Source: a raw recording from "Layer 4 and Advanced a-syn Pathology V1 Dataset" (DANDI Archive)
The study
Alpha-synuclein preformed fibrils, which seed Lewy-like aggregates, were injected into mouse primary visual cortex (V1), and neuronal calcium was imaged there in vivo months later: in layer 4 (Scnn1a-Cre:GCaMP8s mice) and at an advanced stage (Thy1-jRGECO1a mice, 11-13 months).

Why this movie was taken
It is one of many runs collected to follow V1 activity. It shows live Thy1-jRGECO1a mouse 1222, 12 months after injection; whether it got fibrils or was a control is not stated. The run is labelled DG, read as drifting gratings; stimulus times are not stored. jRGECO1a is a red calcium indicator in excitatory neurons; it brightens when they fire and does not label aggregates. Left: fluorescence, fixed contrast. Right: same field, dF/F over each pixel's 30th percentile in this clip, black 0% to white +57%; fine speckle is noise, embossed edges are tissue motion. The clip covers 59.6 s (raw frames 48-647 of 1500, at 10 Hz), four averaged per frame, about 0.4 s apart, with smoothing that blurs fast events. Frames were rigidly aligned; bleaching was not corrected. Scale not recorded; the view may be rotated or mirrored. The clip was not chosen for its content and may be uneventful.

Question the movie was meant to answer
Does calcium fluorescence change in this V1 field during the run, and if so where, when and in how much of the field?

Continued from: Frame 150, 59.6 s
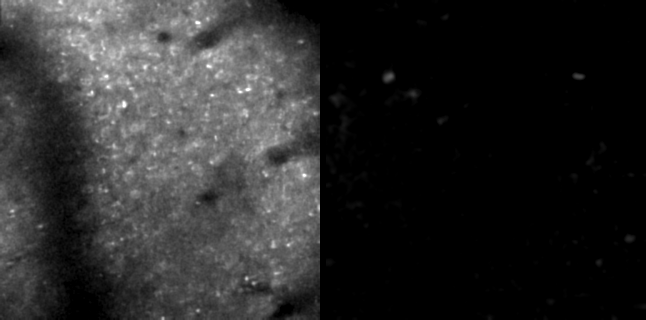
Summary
Excitatory V1 neurons admit calcium when they spike. jRGECO1a reports this as brightening, which fades as calcium is cleared. Neuropil pools the signal of many processes and out-of-focus cells. Here, a few neurons at a time fired for about half a second to two seconds, then fell quiet as others took over.

Activity began with scattered cells (0 s), became an upper-field burst (3.2-4.4 s), then recruited a mid-field row (8.8-9.2 s). A relay of single neurons followed (12.8-15.6 s), then a longer wave (17.2-19.2 s) and three distant cells firing together (22.4-22.8 s). Small groups recurred at 25.6-31.2, 35.2, 37.2-38.0, 41.2 and 54.4-55.2 s. Between them came lulls, notably at 12.0, 16.4, 33.6, 45.2, 53.2 and 56.8-58.0 s.

Neuropil rose and fell with the number of active somata, suggesting shared input. Bodies that stay bright without firing did not follow these swings, so illumination and blood volume are unlikely to be their main cause. Over the minute neuropil lost about 25% and these bodies about 14%, so bleaching or slow drift explains part of that decline, and falling activity may explain the rest.

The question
Yes, calcium fluorescence changes, and the movie answers this partly. The secure changes are compact somatic transients, from none to about a dozen cells at once, together never more than about 2% of the tissue. They arise throughout the field, including across the large vessel, and recur throughout the clip. The best evidence is at 8.8 s, when four mid-field cells stand out and two exceed +57%, with matching raw brightening; 22.4-22.8, 30.4-30.8 and 54.4 s also show it.

Neuropil changes cover the whole field, including tissue shadowed by the large vessel, and come as swings lasting a second or two. They are probably neuronal in the main, but focus shifts (around 4 and 29 s) and bleaching make their exact size uncertain. Cause, grating tuning and alpha-synuclein effects remain unanswered.

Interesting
1. The same neurons recur with changing partners. One mid-field cell fired at 8.8-11.6, 30.8, 35.2 and 37.2 s, and the cell above the right-hand vessel fired six times between 4.8 and 46.8 s. The two strongest cells at 0 s fired together again at 11.2 s. They could share input or be unusually excitable; V1 ensembles that persist for weeks are known (PMC8376248). Recurrence is likely, because positions match closely; fixed partnerships are unproven. Coactivity over all 1500 frames against time-shuffled traces, with stimulus times, would check it.

2. Several small bodies stay bright in raw fluorescence throughout yet barely change with the network. In other work jRGECO1a accumulates in lysosomes of these mice (PMC6181368), and such deposits are brighter but respond less than the surrounding soma (PMC4846379), so they may be deposits; silent cells or autofluorescent lipofuscin in an aged mouse are alternatives. The mismatch is clear, the cause a guess. Two-wavelength imaging and LAMP1 histology would help separate these.

3. Activity alternates with lulls every 2-6 s, without a significant rhythm. A run from this mouse a month earlier swung every 4.0 s, as a timed stimulus could cause, while a spontaneous run in another mouse also swung without a significant rhythm and by about as much. Gratings, arousal or intrinsic states could therefore all contribute here. Pupil, running and stimulus records, plus a calcium-insensitive reference fluorophore, would test it.

